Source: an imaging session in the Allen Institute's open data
# Inhibitory neurons in visual cortex keep signalling a still pattern, down to which version of horizontal stripes is showing

Inhibitory neurons in mouse visual cortex are often described as generalists that pool their neighbours' activity and turn the local volume up or down. In one novice mouse watching motionless stripes, they did behave that way at first sight. Most responded to a change of picture, and nine in ten became more active when the animal ran.

Beneath that shared activity lay something much more specific. Two of the pictures were the same horizontal grating, one turned upside down, and 42% of the inhibitory cells told them apart. The population went on doing so for as long as the picture stayed, even beyond 20 seconds. Yet only 1% of the cells distinguished the matching pair of vertical gratings. The mouse, meanwhile, seldom reported even a quarter turn of the stripes.

## The circuit and the experiment

Cortical inhibition comes from several families of cells. Parvalbumin (PV) cells inhibit the bodies of excitatory neurons, and somatostatin (SST) cells inhibit their dendrites. VIP cells mainly inhibit other inhibitory cells, while neurogliaform cells spread slow inhibition near the surface. This mouse, a female of four and a half months, made the calcium indicator jGCaMP8s in inhibitory neurons of every family. The recording does not say which cell belongs to which, so every family name below is a guess.

A two-photon microscope followed 548 cells for an hour in a column of primary visual cortex 400 µm wide. Eight planes, each imaged 9.5 times a second, ran from 40 to 320 µm deep, roughly from layer 1 to the bottom of layer 2/3. Cells that appeared twice were counted once. Activity is given as the percentage rise in fluorescence over baseline (ΔF/F), and a "point" is one percentage point of that measure.

The mouse stood head-fixed on a running disc, at the first stage of a change-detection task (Garrett et al., 2020). A static grating filled the screen and switched between horizontal and vertical 292 times, typically every 9 seconds, with no blank between. A lick within a second of a change earned water, and licking too early postponed the change. The mouse caught 50 of 274 scored changes (18%), not reliably better than its licking at sham moments when nothing changed (5 of 36, 14%). Only in the first 20 minutes did it beat the rate expected from its spontaneous licking, by 41% to 26%. It also received 18 free drops.

Each orientation came in two versions, 180° apart. Such a turn leaves the orientation alone but can put bright stripes where dark ones were. The pictures themselves were not available, so this reading, and the names horizontal and vertical, follow the usual convention for the recorded angles.

## 1. Cells distinguish two gratings of the same orientation

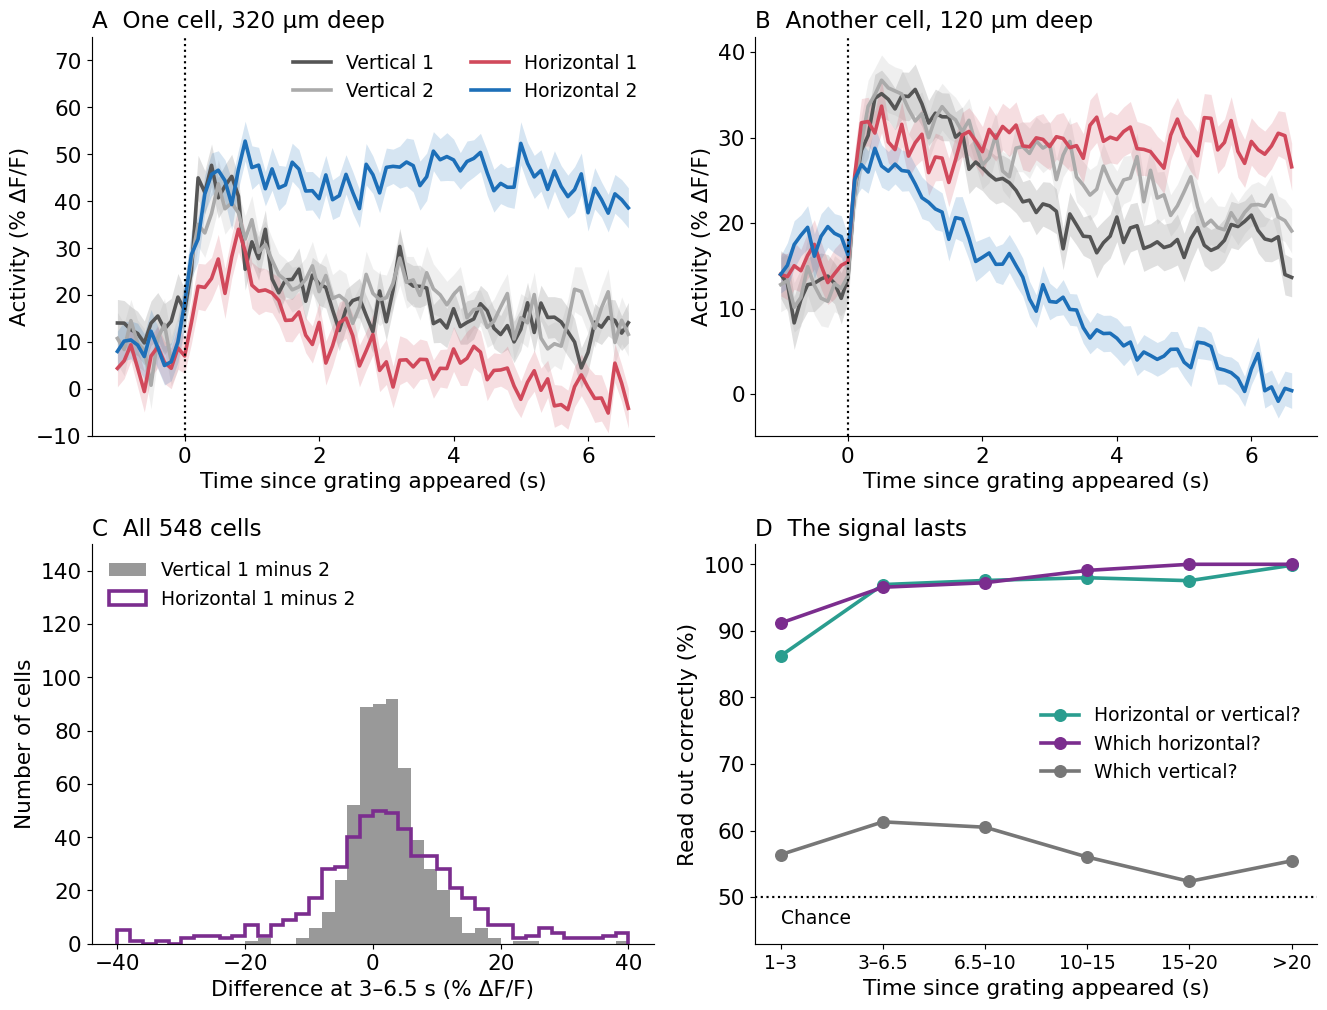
*A, B: two of the most selective cells; shading in all figures is standard error. C: each cell's difference between versions, with extreme values gathered at the ends. D: how often one second of population activity identifies the grating, on presentations not used to train the readout.*

Between 3 and 6.5 seconds after a grating appeared, 229 cells (42%) held different levels of activity for the two horizontal versions. Of these, 145 favoured one and 84 the other, by a median of 13 points. Orientation itself separated 280 cells (51%), by a median of 9 points. For many cells, then, the version of a grating mattered as much as its orientation. Such cells lay at every depth, making up 33–55% of each plane.

The population identified the horizontal version on 97% of presentations, and 30 randomly chosen cells were enough for 90%. Preferences in the first half hour matched those in the second (correlation 0.76). Running did not explain them: the population was right 99% of the time during running and 92% at rest. The count of selective cells also barely moved after allowing for rewards and licks, or for light from the neuropil, the mesh of fibres around each cell. With the labels shuffled, fewer than one cell qualified on average.

The vertical pair was different. Only 6 cells distinguished its versions, and the whole population managed 61%, where chance is 50%.

Probably each selective cell inherits a preference for light or dark at a particular place in the visual field. Other work shows that PV cells, although broadly tuned, differ from their neighbours and are wired most strongly to excitatory cells with similar responses (Znamenskiy et al., 2024). Uneven pooling of that kind would preserve stripe position instead of averaging it away.

One guess for the failure with vertical stripes is eye movement. Head-fixed mice move their eyes mainly sideways (Meyer et al., 2020), which would shift vertical stripes across the retina while leaving horizontal ones in place. The eyes could not be followed here, and the cells offer little support. Their activity fluctuated about as much under either orientation. The selective cells were also no more variable from one vertical presentation to the next, although wandering gaze should have made them so. The two vertical pictures may simply have been more alike in the part of the screen these cells watched.

## 2. The shared burst adapts, but the pattern does not

A change excited 424 cells (77%) within 0.7 seconds, starting within one imaging frame. Sham changes excited none. During steady running, mean activity peaked 10 points up at 0.3 seconds and halved within 2 seconds. By 6 seconds it was within a point of its level under the previous grating. Calcium outlasts firing, and the firing inferred from it had lost about nine tenths of its burst within a second.

The selective signal ran the other way. The gap between the horizontal versions reached half its final size at 1.7 seconds and levelled off after 4. Much of that slow growth is probably calcium accumulating, since inferred firing showed most of the difference within the first half second. Then it stayed. In the 30 horizontal presentations that lasted over 15 seconds, the gap was 17 points at 3–6.5 seconds and still 17 points at 11–15 seconds. Beyond 20 seconds, the population gave the orientation (31 presentations) and the horizontal version (13 presentations) correctly at least 99% of the time.

The previous picture left a trace as well. Several seconds into an unrewarded vertical grating, the cells revealed which horizontal version had come before on 78% of occasions, or 65% from inferred firing. That trace was neither a copy nor a negative of the earlier pattern, and its source is unclear.

The cells probably receive two kinds of drive: a broad one that adapts within a second, and a selective one that persists. The second could come from sustained responses in the retina and thalamus. Small movements may refresh it, since the longest presentations were those that the mouse prolonged by licking. An unchanging picture evidently keeps shaping which inhibitory cells are active long after the shared burst has subsided.

## 3. The fibres show a smooth gradient, while the cell bodies are intermingled

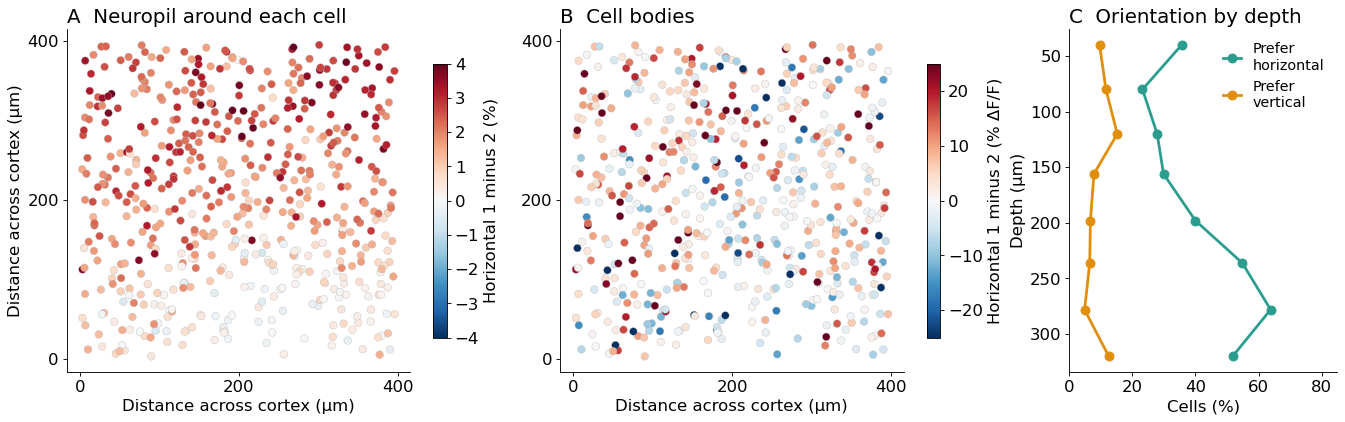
*A, B: preference between the horizontal versions, seen from above with all depths overlaid; note the different colour scales. A shadow covers much of the lower edge. C: share of cells with a lasting orientation preference.*

The inhibitory neuropil favoured the same horizontal version almost everywhere, and nowhere reliably favoured the other. Its preference grew across the column, from about 0.5% of its fluorescence at one edge to 2.5% at the other, and the slope pointed the same way in all eight planes. The weak end lay in a shadow, probably cast by a blood vessel, but most of the slope remained when that strip was left out. The vertical pair produced a less certain slope, under half as steep, in a different direction.

Cell bodies followed this gradient only loosely, and more than a third of the selective cells favoured the version that the neuropil did not. Position along the slope correlated with preference at about 0.7 for the neuropil and 0.2 for the cells. Selective cells at different depths but within 50 µm of each other sideways shared a preference 57% of the time, against 53% for pairs at any distance. Even that small excess disappeared under a stricter allowance for neuropil light.

Visual cortex maps visual space, so one guess is that the slope is a faint image of part of a stripe. Patches dominated by light-preferring or dark-preferring neurons, known in mouse visual cortex (Tring et al., 2022), could also contribute. The slope was not a fixed map, however. It was steeper at rest and shifted direction during running, so gaze or blood flow may help shape it. Whatever its source, the fibres, which average over many cells, show a regional trend that individual cells largely override.

## 4. Deeper cells favour horizontal stripes

Among cells with a lasting orientation preference, 225 favoured horizontal and 55 vertical, a ratio of four to one. The bias grew with depth. Horizontal-preferring cells made up 30% of the upper four planes (40–156 µm) and 54% of the lower four (198–320 µm), peaking near 65% at 278 µm. Vertical-preferring cells made up 12% and 7%.

Averaged over all cells the bias was modest, about 6 points in the lower planes and an unreliable 3 points in the upper ones. In the lower planes it appeared both during running and at rest, and the neuropil showed the same trend with depth.

Only two orientations were shown, and one horizontal version drove the cells more than the other, so some of the bias may reflect where the stripes happened to fall. About 100 cells preferred each horizontal version to vertical, against 20 that preferred vertical to both. These consistently horizontal cells were still commoner at depth, making up 26% of the lower planes and 11% of the upper. One guess is that deeper inhibitory cells, nearer the main thalamic input, pool excitation that itself leans towards horizontal.

## 5. Running lifts nearly every cell and enlarges the visual response

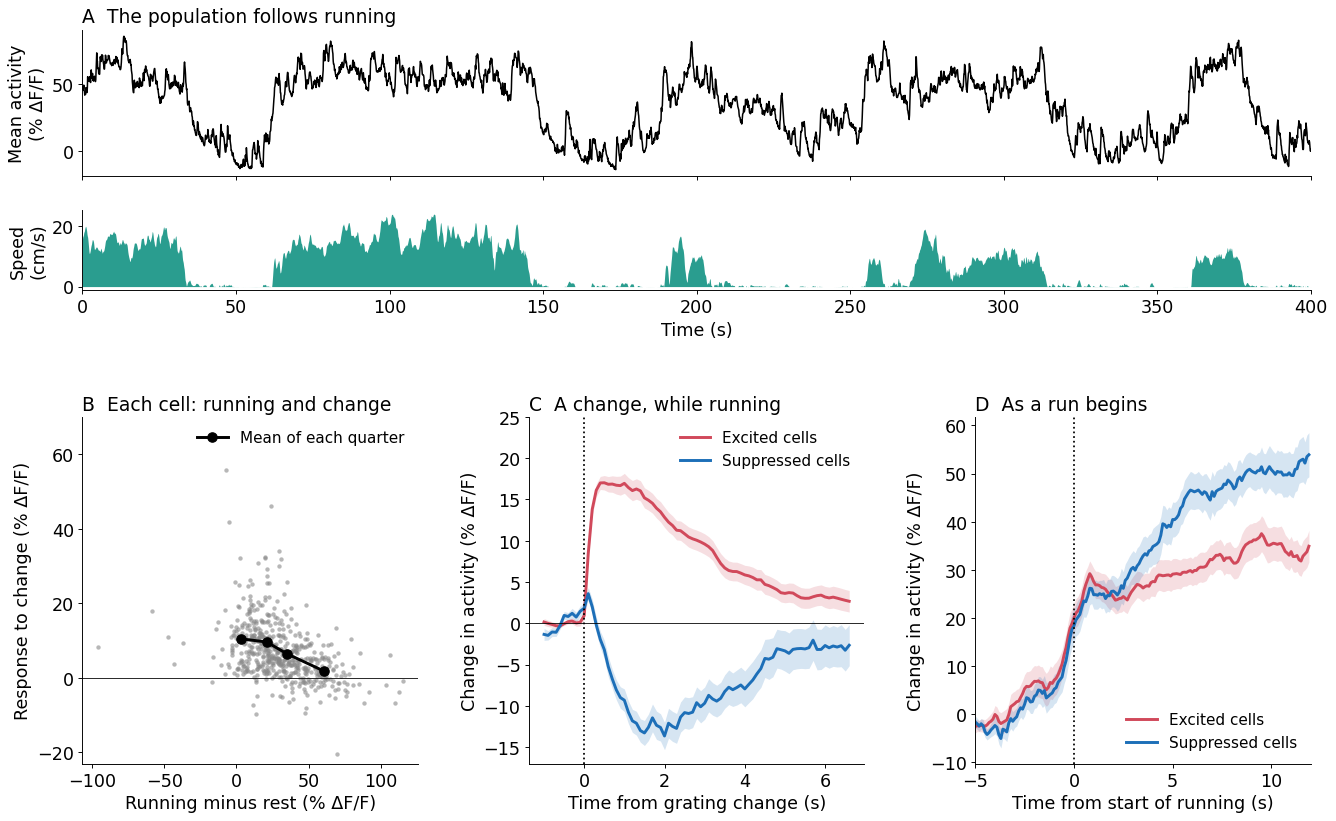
*A: 400 seconds of the session. B: the cells that running lifts most respond least to a change. C: excited and suppressed cells, chosen on one half of the changes and shown on the other. D: the two groups at 31 starts of running.*

The mouse ran for 51% of the session, typically at 12 cm/s. Running raised activity in 493 cells (90%) and lowered it in only 11. Mean activity went from 16% to 45% ΔF/F, a step about four times the average response to a grating change. The median cell gained 28 points, and the middle half of cells gained 14 to 44. In 95% of the lifted cells, the rise exceeded that of the surrounding neuropil.

The population behaved more like a switch than a speedometer. It already stood at 40% ΔF/F during a slow walk and reached only 50% above 20 cm/s.

Running also enlarged the response to a change. Without licking, and measured against comparable moments with no change, that response was 9 points during running and 3 at rest. It was larger in 240 cells and smaller in 12. Including the trials with licks narrowed the contrast to 8 against 5 points.

The two influences favoured different cells, however. The quarter of cells most lifted by running answered a change with 2 points, and the least lifted quarter with 10 (correlation across cells −0.48). A saturated indicator is an unlikely cause, because a similar relation held at rest, when the cells were far from their ceiling.

Other work shows that running recruits PV, SST and VIP cells alike when a picture is present (Pakan et al., 2016), and that the strength of this modulation follows a cell's molecular type (Bugeon et al., 2022). The lift here probably combines neuromodulators such as acetylcholine with stronger local excitation, in proportions that differ between types. Running and arousal cannot be separated without a measure such as pupil size.

## 6. A change suppresses a small group of cells that running strongly drives

During steady running, 47 cells (9%) fell below their previous level 1 to 2.5 seconds after a change, while 314 (57%) remained above it. On changes not used to pick the cells, the suppression averaged 12 points. It was deepest at about 2 seconds and had mostly lifted by 5. Three quarters of these cells dipped for both orientations, so they were responding to the change itself more than to losing a favoured picture. Their raw fluorescence fell while the neuropil around them brightened.

The same cells stood out when a run began. They gained more from running than the excited cells did, a median of 39 points against 24, and they gained it in two stages. Both groups jumped together at the start. The excited cells had reached four fifths of their final level by 0.7 seconds, whereas the suppressed cells climbed again and needed 5 seconds.

The mouse often slowed briefly after a change, and the dip was only about half as deep when it did not. Slowing alone was not enough, though: 162 spontaneous slowdowns produced no fall at all. At rest, the suppression could not be reliably told from an ordinary decline in activity.

These cells resemble VIP cells, which running excites, high contrast suppresses and SST cells inhibit (Millman et al., 2020). A reasonable guess is that each change recruits other inhibitory cells, which turn this group down for a few seconds. Reversing a disinhibitory circuit in this way could briefly restrain the excitatory cells' dendrites.

## 7. At rest, the mouse's own movements outweigh the picture and the reward

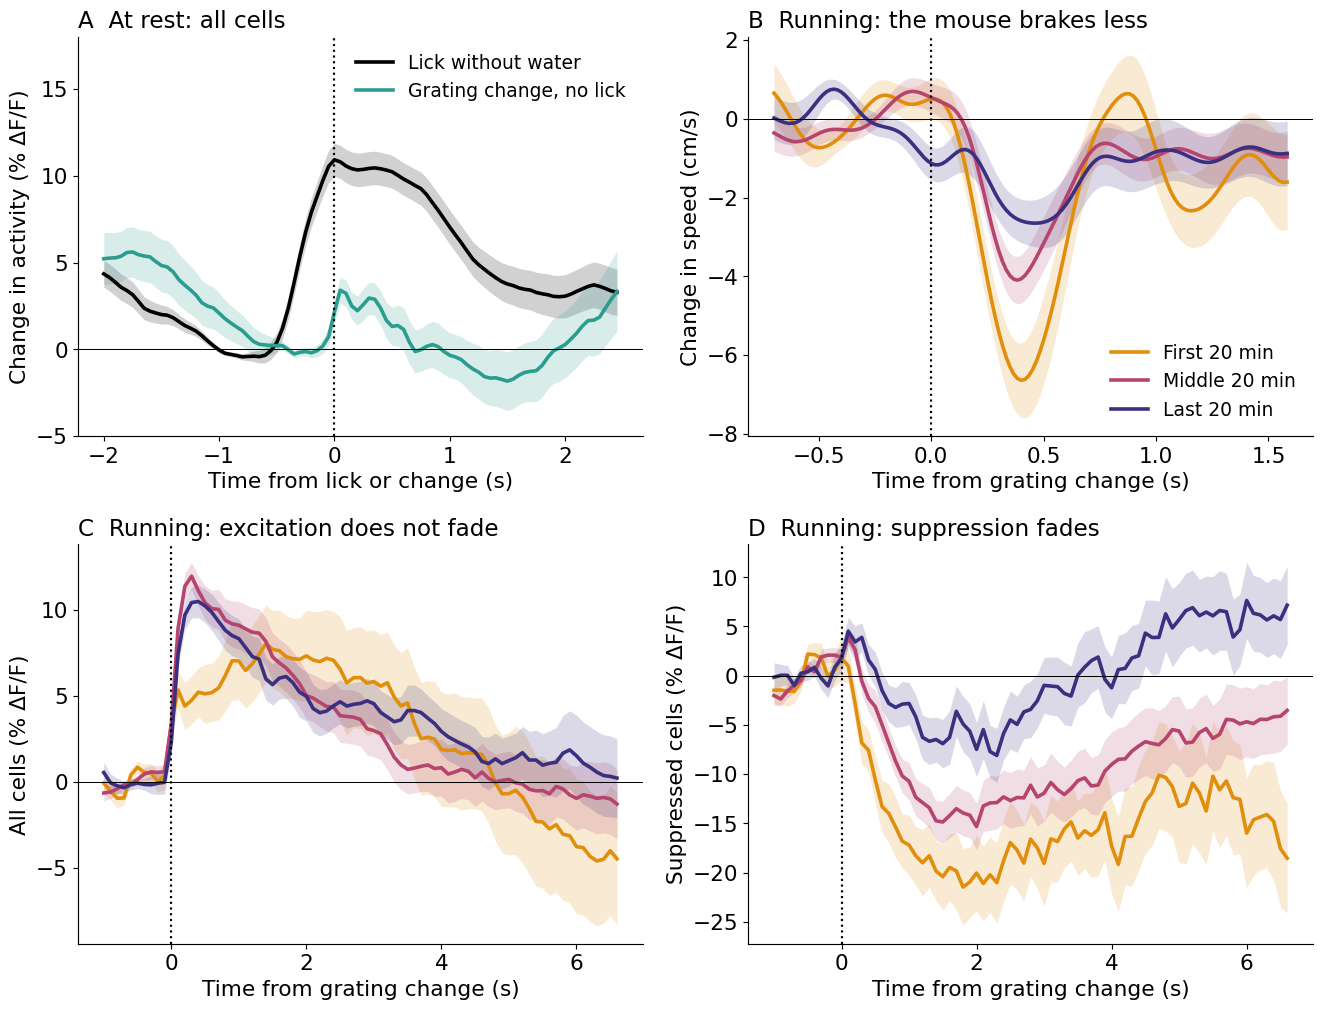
*A: a spontaneous lick and a grating change in the resting mouse. B–D: changes without licks during running, by third of the session.*

When the resting mouse began licking with no change and no water (138 occasions), 503 cells (92%) became more active. The mean rise of 10 points was about three times the response to a grating change at rest. It began 0.4 seconds before the tongue touched the spout. Small fidgets of the disc without a lick brought a similar rise, 11 points over 27 occasions, so the signal is not specific to licking. Movement of the tissue should brighten some cells and dim others, yet only 4 cells dimmed.

Water added little excitation. After allowing for running, 21 cells were more active just after rewarded changes and 13 were less active. Most of the 21 lay at about 200 µm or deeper, and like almost every other cell they also responded to dry licks. Over the next few seconds mean activity was about 5 points lower than after unrewarded changes, mainly when the running mouse pulled up to drink. At rest, licks that delivered water raised mean activity no more than dry ones, although 27 cells responded more and 38 less.

VIP cells across the cortex are known to respond to reward (Szadai et al., 2022), and a few such cells could be hidden here. The dominant signal, though, looks like a brief arousal or motor command that accompanies any small movement, probably through the pathways that running engages for longer.

## 8. Over the hour, braking and suppression fade while excitation persists

Even when it did not lick, the mouse noticed the changes. On 133 changes during running with no lick or reward, it braked within about 0.2 seconds, slowing from 13.7 to 9.7 cm/s at 0.4 seconds. Comparable moments without a change showed no slowing. This reaction waned: the mouse shed 53% of its speed in the first 20 minutes, 24% in the next and 16% in the last. The share of changes it caught fell as well, from 41% to 15% to 7%, along with its spontaneous licking.

The excitation of the inhibitory cells did not follow. During running it was 5, 10 and 9 points in the three periods. The early rise is not reliable once speed and braking are allowed for, but there was no decline. At rest the response did shrink, from 8 to 4 points, though those trials include licks, which lift the cells by themselves. The cells' earliest response was about the same on changes the mouse caught and changes it missed.

The suppression, in contrast, faded along with the braking, from 20 points to 14 and then 6. Stronger braking also went with deeper suppression on single changes (correlation 0.35). The focal planes drifted by 4.5 to 16 µm during the hour, so slow trends deserve caution. Still, these cells did not simply slip out of view, because their running signal doubled over the same period.

One guess is that a change sends two messages. A sensory message excites most inhibitory cells and is still intact after nearly 300 changes. An alerting message interrupts the stride, deepens the suppression of the running-driven cells, and habituates. Declining thirst could produce a similar trend, and one session cannot decide between them.

## What this circuit appears to do

In this one column of one novice mouse, behaviour set the overall level of inhibitory activity, and visual change briefly pushed most cells up and a few down. The picture itself set a stable pattern of which cells were most active. Whatever kept this mouse from earning more water, the orientation of the stripes was plainly present in its visual cortex. Whether the fine-grained pattern imposes equally fine-grained inhibition on excitatory neurons, which were not recorded, remains open.

